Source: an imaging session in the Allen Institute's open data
# When the neuron that earns water falls quiet, three neighbours become more active

A thirsty mouse could earn water by raising the activity of one neuron in her motor cortex. Five times in 23 minutes that neuron fell almost silent for one to two and a half minutes, and the water stopped. The cortex around it did not simply shut down. Three other cells became more active, and they tended to peak in the same order. One usually flared within seconds of the last drop, before the next trial had failed. When the rewarded neuron came back from its two longest silences, it produced some of its strongest activity of the session.

Success in this session therefore followed a slow alternation between two states of the circuit, with no sign of learning. All measurements below come from one session in one mouse. Results from other work are attributed, and the proposed mechanisms are untested.

## The circuit and the task

Layer 2/3 of motor cortex combines input from sensory cortex, thalamus and frontal areas and passes it to the deeper layers that command movement. Its cells also receive neuromodulators, such as noradrenaline and acetylcholine, whose release varies with arousal. A brain–computer interface makes one of these cells matter to the animal directly. Mice typically learn within minutes to raise the activity of this "conditioned neuron", while most surrounding cells change little (Daie and colleagues, 2026, bioRxiv preprint).

Here a head-fixed, nine-month-old female was imaged 150 micrometres deep in primary motor cortex, 58 times a second. She carried a gene for the calcium indicator XCaMP-G, whose fluorescence rises when a cell fires. The experimenter picked 28 cells, whose signals also contain some brain movement and stray light from surrounding tissue. Their types, and the amount of training the mouse had had, are not recorded.

Each trial began with a tone. A water spout then crept toward the mouth, and the brighter the conditioned neuron, the faster it moved. If the spout covered 7 millimetres within 10 seconds, a lick released water. The spout withdrew three seconds after a miss. After a reward it stayed for 3 to 12 seconds, until the neuron had quietened. The next tone followed within a second. The mouse earned water on 60 of 115 trials.

Activity is given as a percentage above each cell's resting fluorescence. A "burst" is a rise of at least half the resting level within a fifth of a second, which probably takes several spikes. Isolated bursts in the conditioned neuron reached about 120% and fell by half in a third of a second. Most cells made few. Eighteen of the 28 burst less than once a minute, and four cells supplied 69% of all 1,682 bursts.

## The conditioned neuron alternates between work and silence

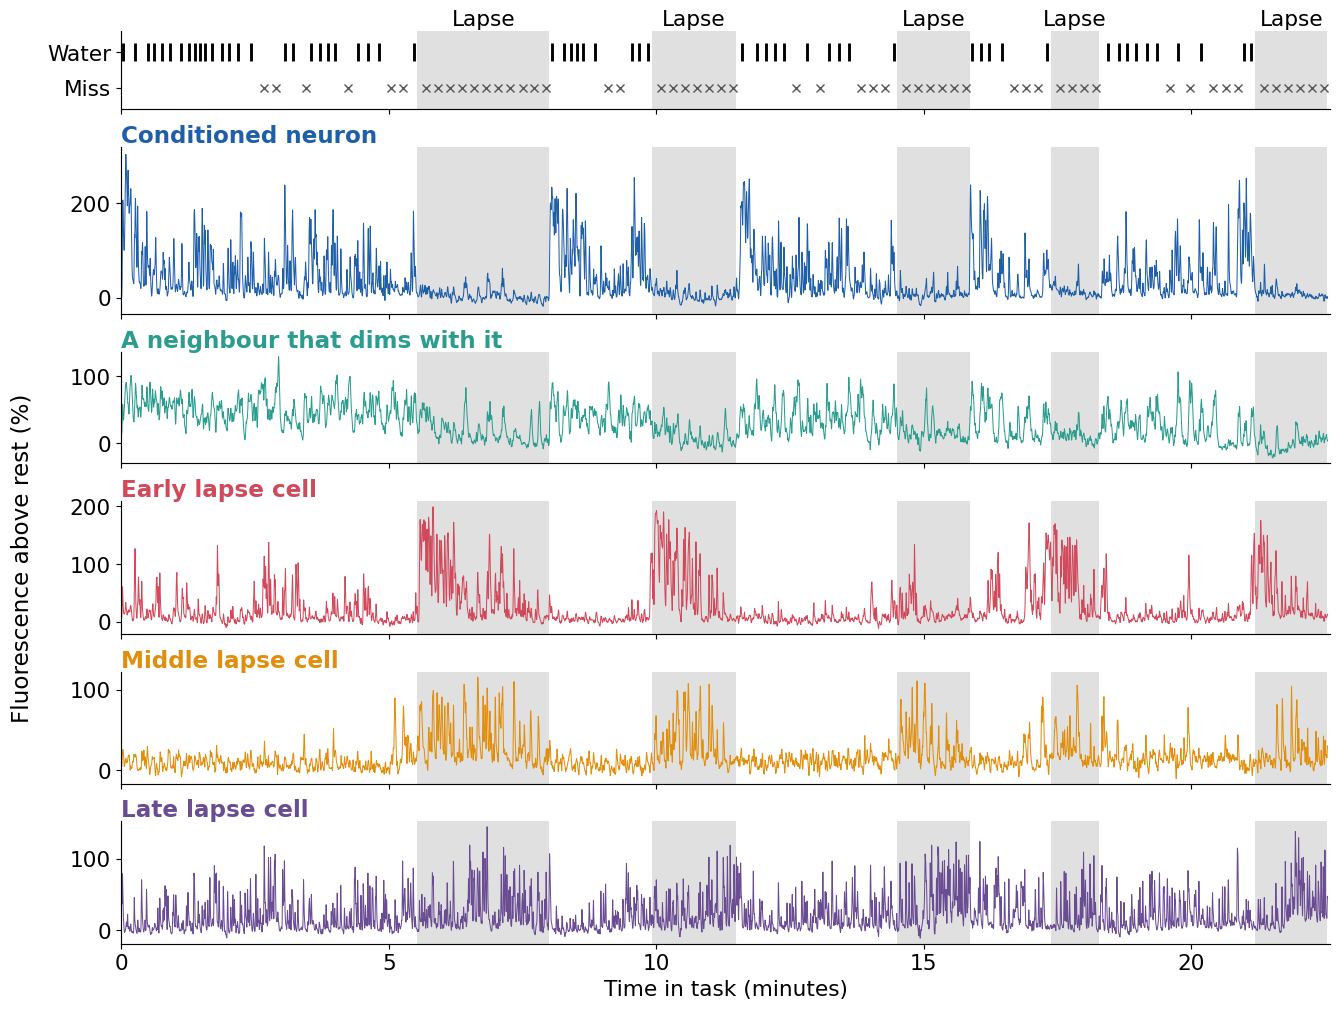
The first 14 trials all succeeded, in a median of 2.2 seconds. During these two minutes the spout's sensitivity was cut in two steps to about a third, where it stayed. The neuron now had to average roughly 27% above rest for a whole trial, and it succeeded on 46 of the remaining 101.

The failures clustered. A success followed a success 63% of the time, but followed a miss only 30% of the time, a streakiness that shuffled trial orders almost never matched (p = 0.0005). Five runs of four or more misses, called lapses here and shaded in the figure, lasted 148, 94, 81, 54 and 81 seconds. The last was cut short by the end of the recording. Together they filled a third of the session.

A miss means by definition that the conditioned neuron did too little, but the depth of its silence is informative. It burst 22 times a minute in the working periods between lapses and twice a minute within them. It stayed quiet between trials too. During a short recording before the task, with nothing to gain, it had burst 15 times a minute. In a lapse it was thus far less active than when the mouse was simply sitting in the rig.

Practice did not strengthen it. Across working trials at the final difficulty, its activity averaged 63% in the first half and 48% in the second, with no reliable trend. The tone brought no average increase either. Simple satiety fits poorly, because the mouse resumed work four times and collected every reward she earned. More probably, an input that the neuron depends on came and went with the animal's state.

## Three neighbours become more active in the lapses

Seven other cells dimmed with the conditioned neuron, by 6 to 23 percentage points, although for some this mainly reflected the absence of drinking. Three cells did the opposite. From the timing described below, they can be called the early, middle and late lapse cells. The early cell's mean activity rose from 15% in work to 45% in lapses, the middle cell's from 12% to 29%, and the late cell's from 18% to 29%. The middle cell went from about one burst a minute to nearly nine. (Its trace is adjusted for a minute of apparent optical shadow outside the lapses.) The remaining 17 cells changed less or inconsistently.

A lapse was more than a string of ordinary failures. The 27 unconditioned cells distinguished misses inside lapses from other misses on 47 of 55 trials, using a rule learned from other parts of the session. With the spout far away and no licking in either state, the early cell still averaged 41% in lapses against 11% in work, and the middle cell 28% against 11%. The late cell's difference shrank to six points, so its preference is the weakest. It also burst as readily before the task as in lapses, about 30 times a minute against 26. The early and middle cells were quiet before the task, so a lapse was not simply a return to that earlier state.

Slow drift cannot explain changes that reversed repeatedly. The brain did sit about 1.5 micrometres to one side during lapses, perhaps from a change of posture. At matched brain positions, however, the conditioned neuron still fell by 35 points and all three lapse cells still rose.

There is a precedent for such opposite changes. In layer 5 of mouse motor cortex, the passage from quiet wakefulness to movement suppresses some neurons and excites others, and the excitation depends on noradrenaline (Schiemann and colleagues, 2015, Cell Reports). A similar division in the upper layers could produce what is seen here.

## A lapse unfolds in a roughly repeatable order

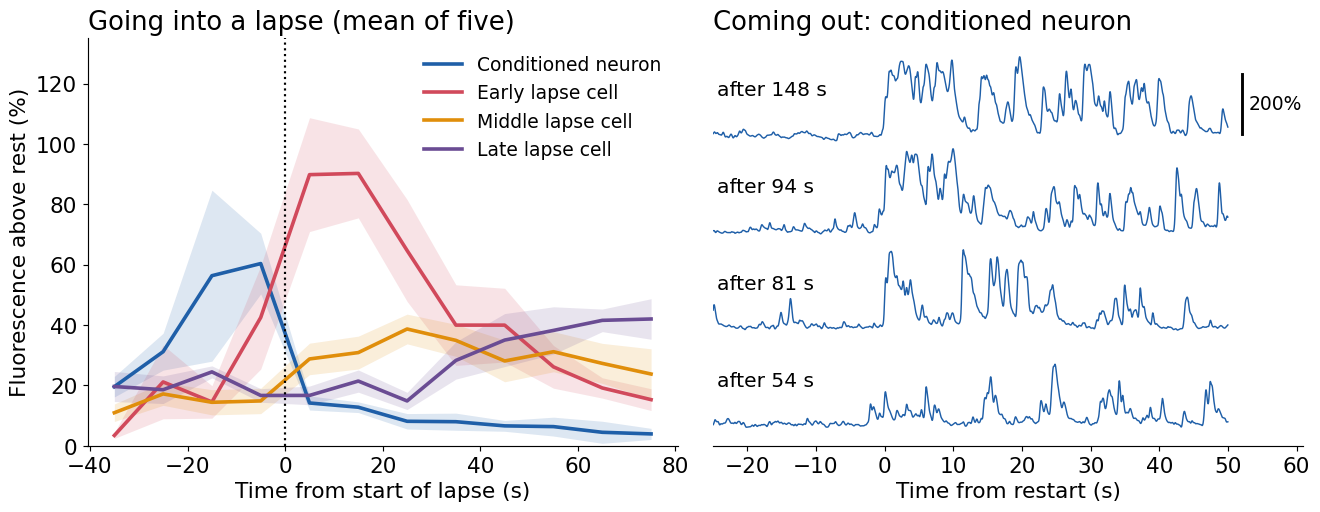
The early cell marked the start of four of the five lapses. Its sustained firing began between 4 seconds before and 6 seconds after the last reward, about when the conditioned neuron fell quiet. During the first failing trial of those lapses it averaged 93% to 128%. At the start of the 12 short runs of misses from which the mouse soon recovered, it averaged only 1% to 30%. The change of state therefore came before the lapse's first failure was complete, and cannot have been a reaction to losing that reward, although before the fourth lapse the cell had already flared during earlier misses. In the third lapse it responded weakly and late. It also had briefer active spells that led to no lapse.

The early cell then faded, as the left panel shows, from 90% in the first 20 seconds to 17% after a minute. The late cell climbed from 19% to 42% over the same interval. In its slow rise and fall, the early cell peaked 1 to 16 seconds into a lapse, the middle cell at 18 to 46 seconds, and the late cell at 40 to 89 seconds. That order held in all five lapses, twice by only about two seconds. The briefer peaks of the middle and late cells sometimes came in the reverse order.

The unconditioned cells thus carried a rough measure of a lapse's age, at least for its first 80 seconds. Over that span, in a lapse not used to set up the estimate, their activity gave the elapsed time with a median error of 14 seconds, against 20 seconds for a constant guess. The fading of the early cell alone did nearly as well. Over whole lapses the advantage was slight, 21 seconds against 25.

This needs no dedicated clock. If arousal or muscle tone sinks gradually, and each cell is most excitable at a different level, the cells will peak in turn. Adaptation of the early cell to a steady input could contribute as well.

## The conditioned neuron returns with an overshoot

The right panel shows the four recoveries. After the two longest lapses, the conditioned neuron jumped from silence to a plateau, averaging 185% and 192% over ten seconds. Ordinary onsets of activity during work were followed by a median of 48%, and none of 74 exceeded 138%. The only stronger ten seconds in the task came at its very opening. Within a minute, each plateau had subsided to the usual working level.

The shorter lapses ended more modestly, at 89% after the 81-second lapse and 41% after the 54-second one. Four cases can only hint that longer silences give larger returns. The first recorded lick followed the neuron's return by 0.8 to 2.9 seconds, but no lick could register until the neuron had brought the spout within reach, so the mouse may have stirred first.

The plateaus went far beyond what the task required. The two largest continued after the water had arrived, delaying the next trial by five and eight seconds. They look more like a surge of arousal or movement than a measured command to the spout. Recovery from adaptation during the silence might enlarge them. The conditioned neuron and the early lapse cell share this pattern: each tends to fire hardest as its own state begins.

## Cells that alternate over minutes fire together within a second

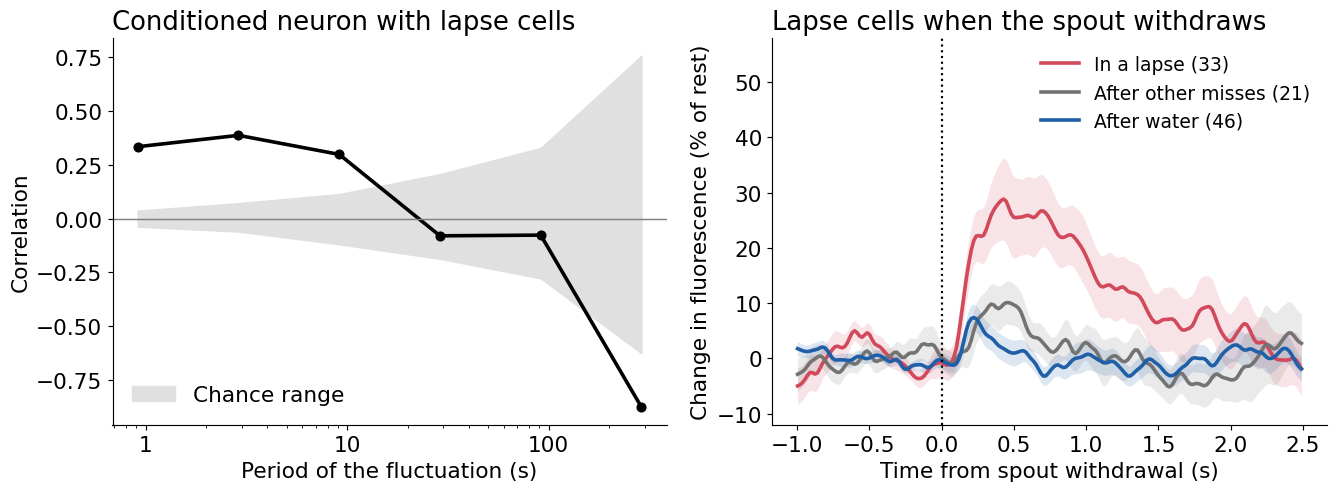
The obvious explanation for alternating groups of cells is that each suppresses the other through local inhibitory neurons. The fine timing gives no sign of it. For fluctuations lasting about three to eight minutes, the conditioned neuron and the three lapse cells were opposed, with a correlation of −0.88. That is expected from the way the lapse cells were identified. As the left panel shows, the opposition had all but vanished for fluctuations of one to three minutes. For those of about three seconds or less, the sign reversed to +0.34. Nearly every recorded cell shared these fast fluctuations with the conditioned neuron to some degree.

During work, 41% of the lapse cells' bursts fell within 0.15 seconds of a burst in the conditioned neuron, against 10% by chance. The early and late cells accounted for this, while the middle cell burst too rarely to judge. Stray light from surrounding tissue is unlikely to be the whole cause, since the bursts were large and the correlation remained about +0.23 after allowing for the signal shared with quiet cells. The conditioned neuron also stayed silent long after the early cell had faded, so that cell alone cannot have been holding it down.

A simple arrangement would fit both timescales. The cells may share brief excitatory inputs, while a slow signal sets how strongly each one answers. The state would then decide which members of one co-active group fire most. Such shared input could also hide any inhibition between them.

## The spout's withdrawal excites lapse cells more during lapses

The cortex was not cut off from the outside world during lapses. When the spout withdrew, the three lapse cells rose by about 22 percentage points over the next second, as the right panel shows. They rose by 5 points after other misses and by 1 point after rewarded trials. The response reached half its height in about 0.2 seconds, before the next tone sounded. It was not confined to these three. About half of the 28 cells brightened at withdrawals during lapses, most of them slightly, but one other cell rose by 28 points and even the conditioned neuron rose by 13.

A larger stimulus does not explain the lapse cells' stronger response. The spout moved back a median of only 3.7 millimetres in lapses, against 5.4 after other misses and 7 after rewards. The response was uneven, however. It was absent in the third lapse, and the difference from other misses was only marginally reliable (p = 0.047, against 0.003 for rewarded trials).

The withdrawal presumably makes a sound and may brush the whiskers. A resting cortex may answer such input more strongly, or a resting mouse may flinch at it. Two of the four recoveries began within a second of a withdrawal and just after the tone, so either may sometimes have roused her. Most withdrawals did not end the lapse.

## The conditioned neuron marks both ends of a lick bout

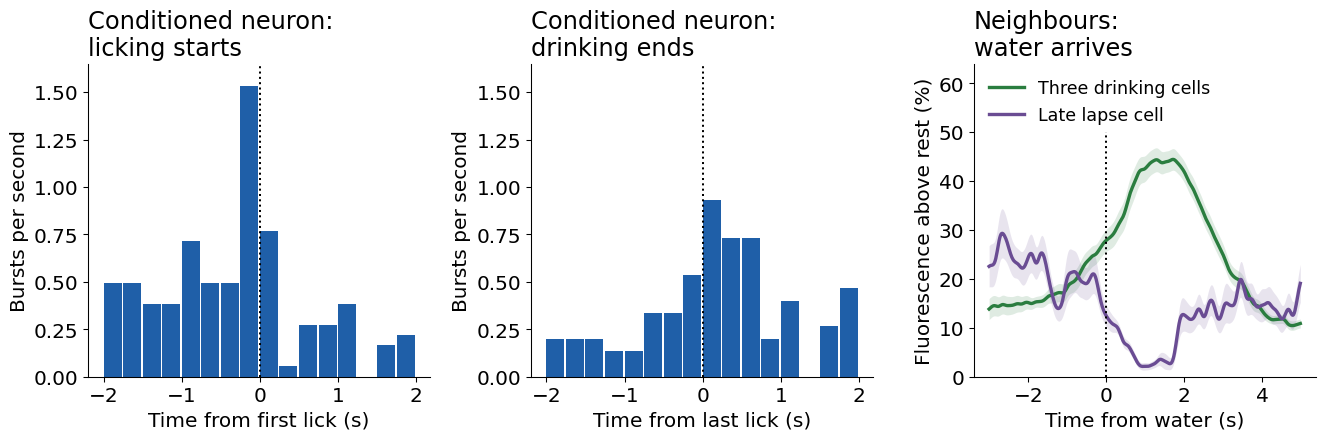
During work, the conditioned neuron was closely tied to the animal's actions. In the quarter second before the first lick of a bout, its burst rate reached 1.5 per second, four times its working average. Half of 73 bouts were preceded by a burst within half a second. The interface itself could create this link, since a burst brings the spout within reach. Yet bursts also preceded 12 of 19 bouts that began while the spout stood still.

The neuron burst less during drinking and then fired again as drinking stopped. A burst came within three quarters of a second of the last lick after 34 of 60 rewards, against 22 expected if it were timed only to the water. These bursts earned nothing, because the trial was over. The neuron may take part in some adjustment of face or posture that opens and closes a bout. If so, the mouse may have been driving the spout with a movement she already made.

Drinking divided the population as a whole. About a second after water arrived, five cells were brighter than before it and ten were dimmer. The three strongest responders peaked at 0.9, 1.5 and 2.0 seconds. They responded about half as much or less to dry licking, although dry bouts also held fewer licks. Most of the ten that dimmed, including the middle lapse cell, hardly burst beforehand, so their dips may reflect brain movement or fading stray light.

The early and late lapse cells did burst less during drinking, the late cell most sharply. Its last bursts came just before the tongue touched the spout. It burst 78 times in the two seconds before bouts began and twice in the two seconds after. So abrupt a stop in the busiest cell recorded suggests active inhibition, or the sudden removal of its input, once rhythmic licking is under way.

## What the lapses might be

Drowsiness is one candidate. Head-fixed mice often fall asleep during imaging (Turner and colleagues, 2020, eLife), and activity in claustrum neurons that project to frontal cortex accompanies both behavioural lapses and reduced responsiveness in sleep (Atlan and colleagues, 2024, Nature Communications). But the early cell's abrupt onset, within seconds of drinking, would equally suit a switch to another waking behaviour, such as grooming or holding a different posture. No pupil, muscle or video record was available to decide.

Even the mouse's disengagement is partly an inference, because licks registered only when the spout was close. There is a little direct evidence. She licked on all 11 misses outside lapses that brought the spout at least 5 millimetres forward, but on only one of three such trials within lapses. Both approaches that she ignored came in the fourth lapse.

With five lapses and 28 hand-picked cells, the proportions here should not be extended to motor cortex in general. The session does show that a neuron used as a control signal can change its burst rate tenfold as the circuit around it changes state, and that a neighbouring cell can mark the change before the next reward is lost.

